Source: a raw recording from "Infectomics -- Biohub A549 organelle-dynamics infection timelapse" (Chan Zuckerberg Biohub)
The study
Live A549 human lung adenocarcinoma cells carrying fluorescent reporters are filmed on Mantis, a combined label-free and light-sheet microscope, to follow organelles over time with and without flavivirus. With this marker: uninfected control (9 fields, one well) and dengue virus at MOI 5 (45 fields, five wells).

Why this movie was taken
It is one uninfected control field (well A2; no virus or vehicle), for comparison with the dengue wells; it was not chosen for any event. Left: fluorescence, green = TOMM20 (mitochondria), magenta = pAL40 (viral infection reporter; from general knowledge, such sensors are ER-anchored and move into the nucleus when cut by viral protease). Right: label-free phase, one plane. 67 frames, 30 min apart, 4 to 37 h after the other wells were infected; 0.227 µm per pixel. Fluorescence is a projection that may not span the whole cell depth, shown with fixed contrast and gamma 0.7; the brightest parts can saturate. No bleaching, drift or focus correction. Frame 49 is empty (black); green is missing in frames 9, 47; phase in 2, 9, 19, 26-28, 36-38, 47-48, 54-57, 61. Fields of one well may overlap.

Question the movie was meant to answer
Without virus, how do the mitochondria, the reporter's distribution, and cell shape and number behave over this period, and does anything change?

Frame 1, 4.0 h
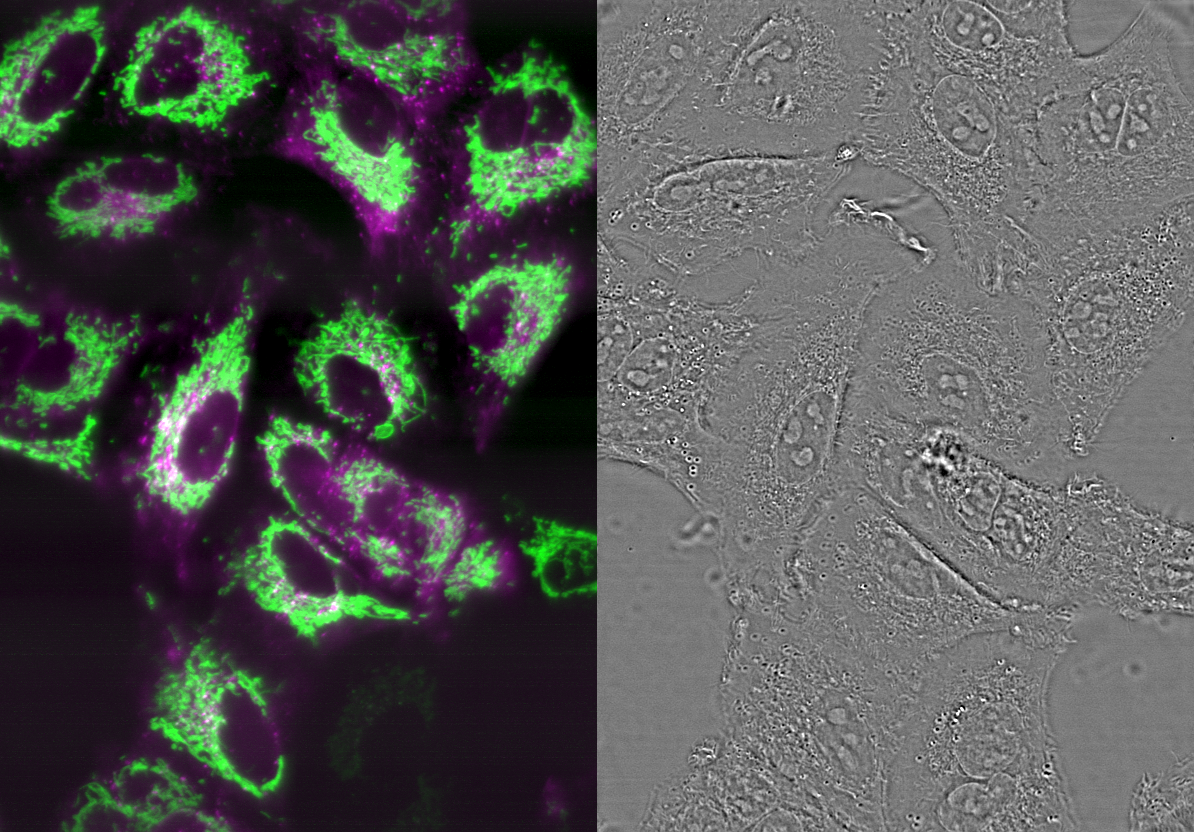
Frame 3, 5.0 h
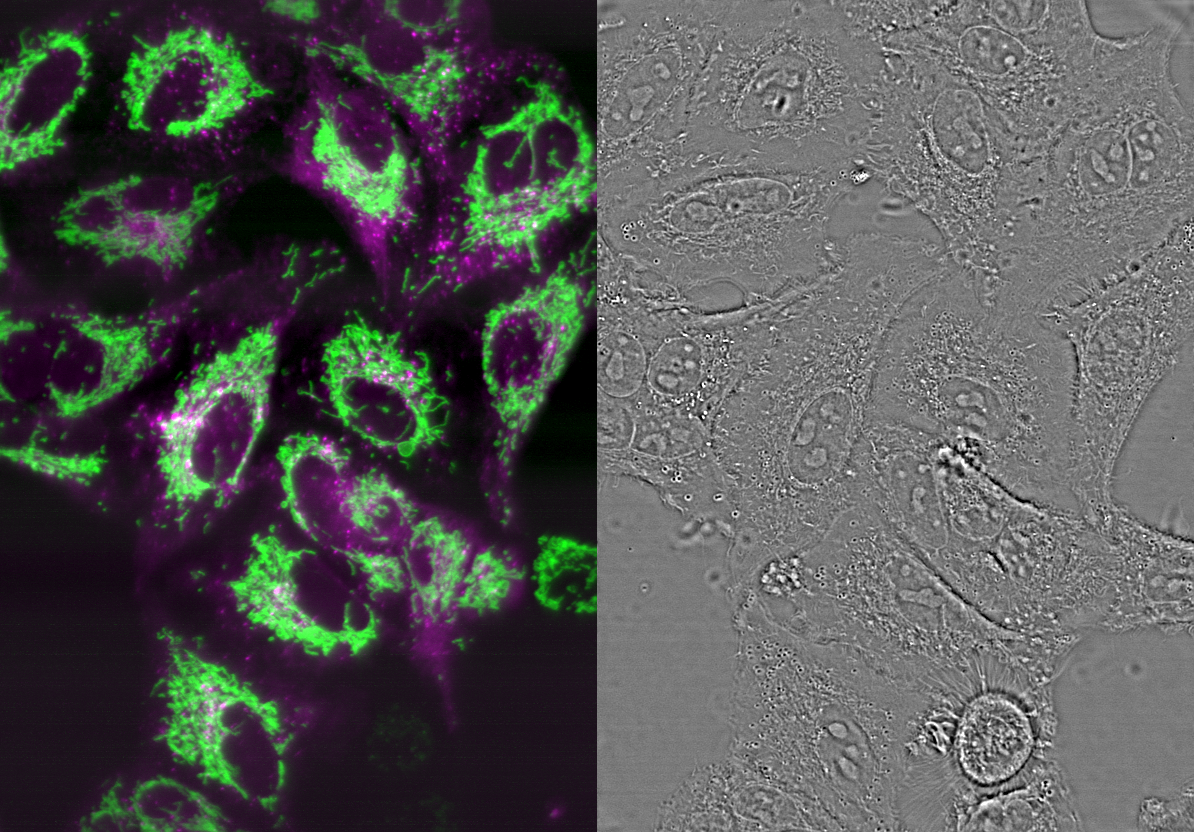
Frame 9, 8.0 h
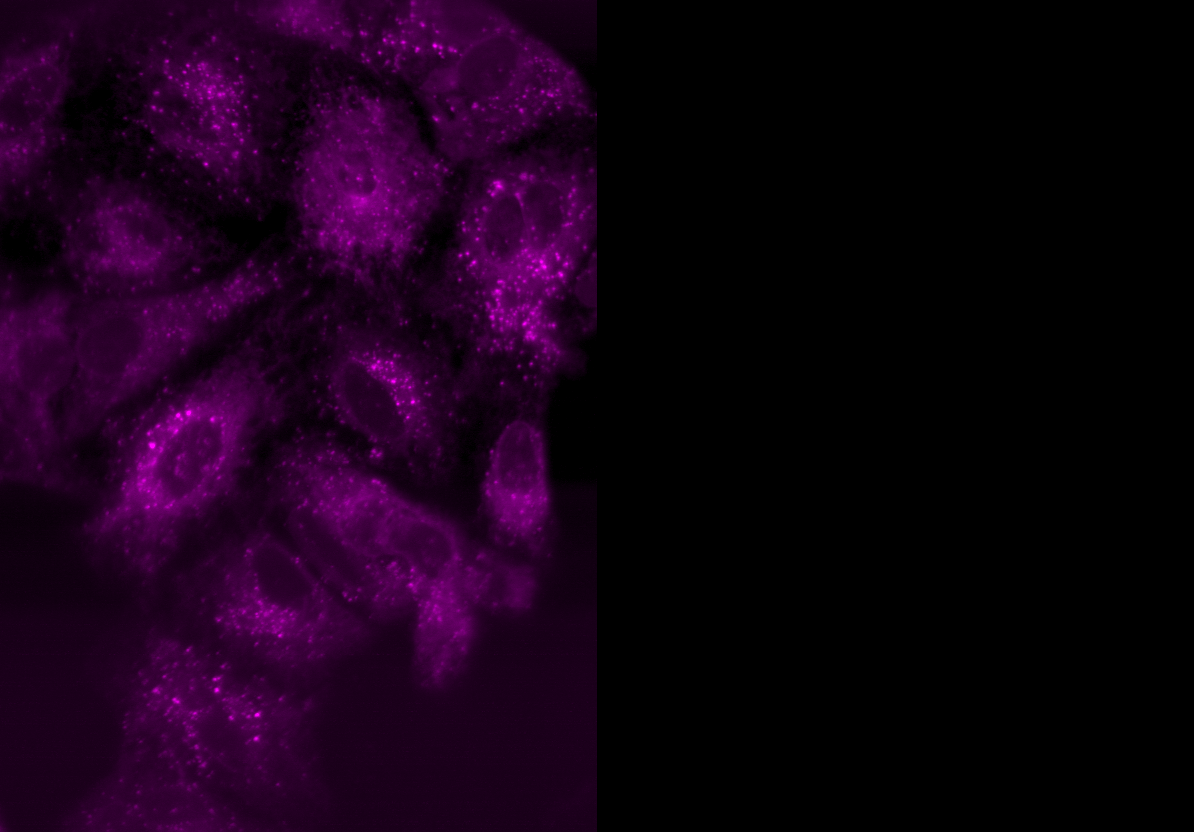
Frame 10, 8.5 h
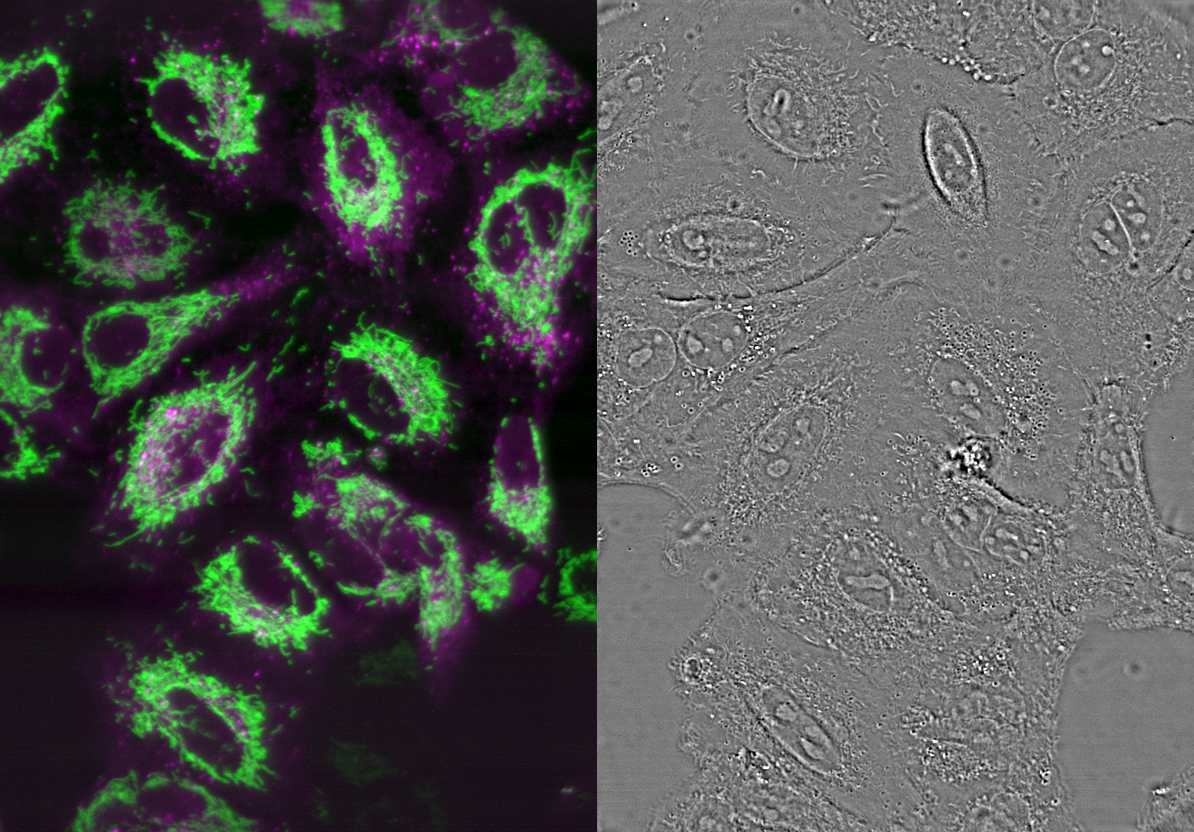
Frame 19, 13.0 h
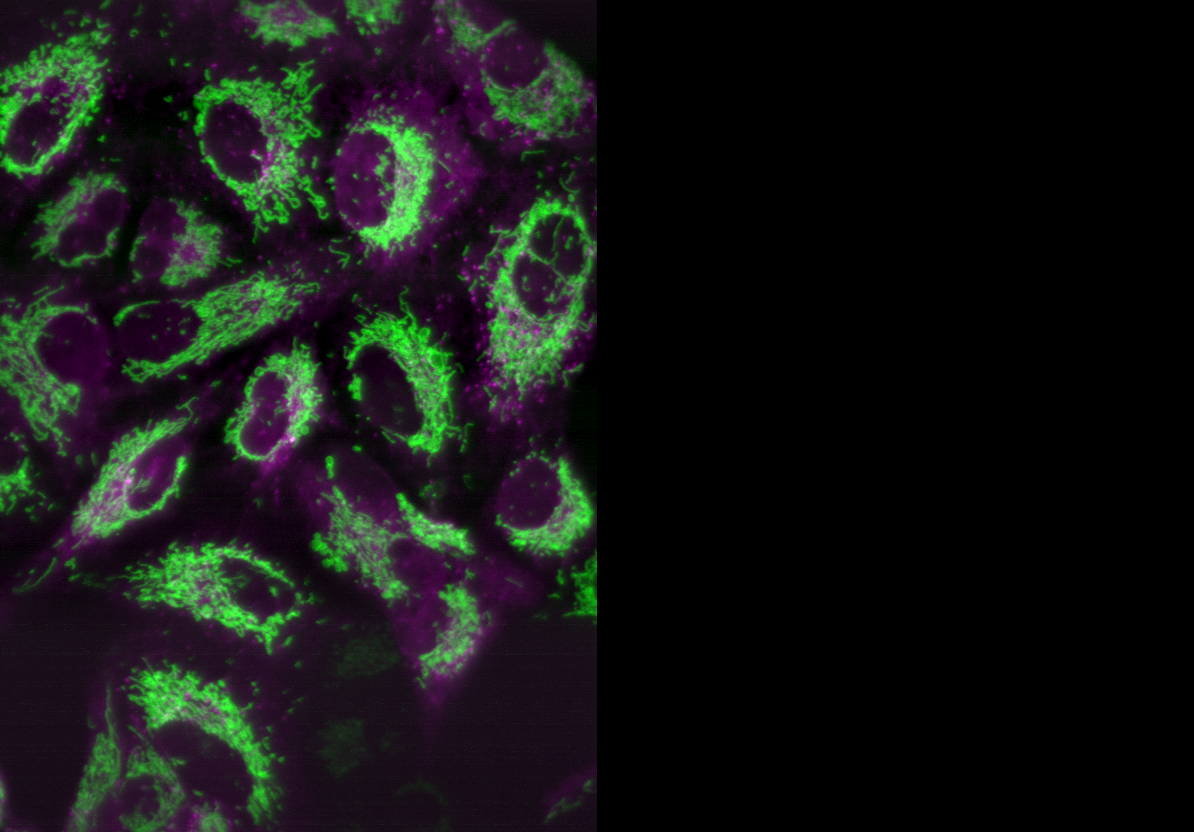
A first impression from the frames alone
A hollow TOMM20-bounded body may last most of the movie, survive mitotic fission and pass to only one daughter. Frames: a ring-like TOMM20 body sits at the lower nuclear pole of the central cell from 4.0 to about 7.5 h. Similar rounded or looped bodies recur at the margin of the same cell, around 12 h and 21.5-25.5 h. After the network breaks into short pieces (27.5 h), a rounded body is present in the right-hand daughter by 28.5-29 h. It stays as a distinct hollow ring at the edge of that daughter's network to 37 h, and the sister shows no comparable one. The notes describe the early and late rings separately and do not link them. Knowledge: mitochondria usually remodel within minutes, and mitotic fission fragments the network. Inference: if this is one structure, it resists fission and refusion and is inherited asymmetrically. It could be a donut mitochondrion, an outer-membrane-derived compartment, mitochondrial membrane wrapped around a lipid droplet or lysosome, or an effect of TOMM20 overexpression. Continuity is not proven: it is hard to follow from about 8 to 21 h and through mitosis.

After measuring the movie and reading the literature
A swollen mitochondrion outlasts a cell division intact
In one uninfected lung cancer cell, an unusually large round body edged with a mitochondrial surface marker, about 3 micrometres wide, was seen for 33 hours and appears to have stayed whole through a cell division and ended up in one of the two daughter cells.

Tests this claim needs and cannot have here: a matrix, inner-membrane or DNA marker, raw z-slices, sampling of mitosis finer than 1 h, and more divisions. The claim is therefore about one body in one cell through one division (1 of 1).

A549 cells are known to carry bloated mitochondria. At 4 h a bright-edged oval lies at the lower pole of the central nucleus. The first reader could not follow it from 8 to 21 h. Close crops show it in every recorded green frame, 64 of 64: it climbs the right flank by 16 h and sits at the top right of the network until 26.5 h, often partly free of the mesh. At 27.5 h the network is short pieces, yet the body is whole at the cell's right edge. At 28.5 h it is in the right daughter, where it stays to 37 h; the sister shows none of that size. Fitted size is about 2.7 µm, larger before 13 h (3.0) than later (2.5-2.8), with no step at division.

Against a single identity: about 22 of 63 steps exceed 3 µm, the two 1-h gaps at mitosis each carry a 10 µm move, its interior look varies, and the mother holds a second, smaller ring. I keep 88% for the same body across mitosis.

The best explanation is a mito-bulb. The nearest opened paper, PMC7993880, reports Tom20-bounded spheroids approaching 3-5 µm in A549, stable for just over 4 h, with no fission seen, and expects longer persistence. What is left as new is the 33 h and the passage through one mitosis. Phase shows a slightly brighter, smoother interior and the reporter is low inside; this fits a swollen mitochondrion but does not exclude a wrapped vesicle or an outer-membrane compartment.

Going to one daughter is what any unsplit object must do. Cause of its resistance to fission, and any bias between daughters, are untested.

Could the projection make it? Overlapping tubules could mimic a ring in single frames, and projection fills a shell's centre, so hollow or filled cannot be told. It cannot readily give a smooth isolated oval over so many frames (for example 22, 55-57, 59-60). Half-hour sampling could hide a swap, mainly at mitosis; the fixed display and dimming affect brightness, not outline.

Comparable bodies were not seen in sampled frames of four other movies (0 of 4), and two detectors failed on control or specificity, so frequency is unknown.

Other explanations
Unrelated or swapped early and late bodies: about 12% across mitosis; for, two 1-h gaps with 10 µm moves and a second ring in the mother; against, same size and look on both sides and a whole body at frame 48.
Mitochondrial membrane around a lipid droplet, lysosome or vacuole: about 9%; for, smoother, slightly brighter phase interior and reporter exclusion (inside/surround 0.68, partly an edge-of-cell effect late); against, no strong refractile droplet seen in the one phase plane.
Outer-membrane-derived compartment or TOMM20 overexpression product: about 9%; one outer-membrane marker cannot exclude it; against, mito-bulbs are reported by Tom20 antibody staining in A549.
Curled or end-on tubule or donut: about 2%; against, signal-bearing centre and rounded outline kept for 33 h.
Projection overlap: about 1%; see full report.
Directed retention by one daughter: untested, n=1.

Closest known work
PMC7993880 (opened in part; PLoS One 2021). Same: A549 in ordinary culture, Tom20-bounded spheroid mitochondria approaching 3-5 µm, stable in size and position live, no fission of them seen. Differs: just over 4 h of recording at 5 min with matrix GFP; authors say longer persistence is likely; passages read (searched for mitosis, mitotic, division, daughter, inherit) report no following through division. Left as new: about 33 h and one mitosis, in one body.
PMC10638388 (not opened, abstract): mito-bulb-like structures in oral cancer cells, stress context.
PMC10336010 (not opened): hypoxia megamitochondria engulfing lysosomes; different trigger.
PMC12621865 (not opened): megamitochondria-like mitochondria in spiny mouse fibroblasts.
PMC4228054, PMC4538849, PMC8186483 (not opened): partitioning of the ordinary network at mitosis.
PMC12807857 (not opened): old mitochondria partitioned unequally in T cells; not one swollen body.

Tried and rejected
Circle-fit tracker: locked onto inner texture; replaced by an ellipse fit around hand-set positions, so positions are not an independent blind track. First ellipse run returned nothing. Template ring detector: failed its positive control (tracked body median 0.46, top hits mesh), discarded. Second detector: a candidate at the body in 62 of 64 frames, but hits elsewhere mostly mesh; rates not used. Suspected ring in the dengue movie: gaps in mesh. Stage drift and bleaching were not measured separately. A count of divisions with bulbs in other cells was not made.

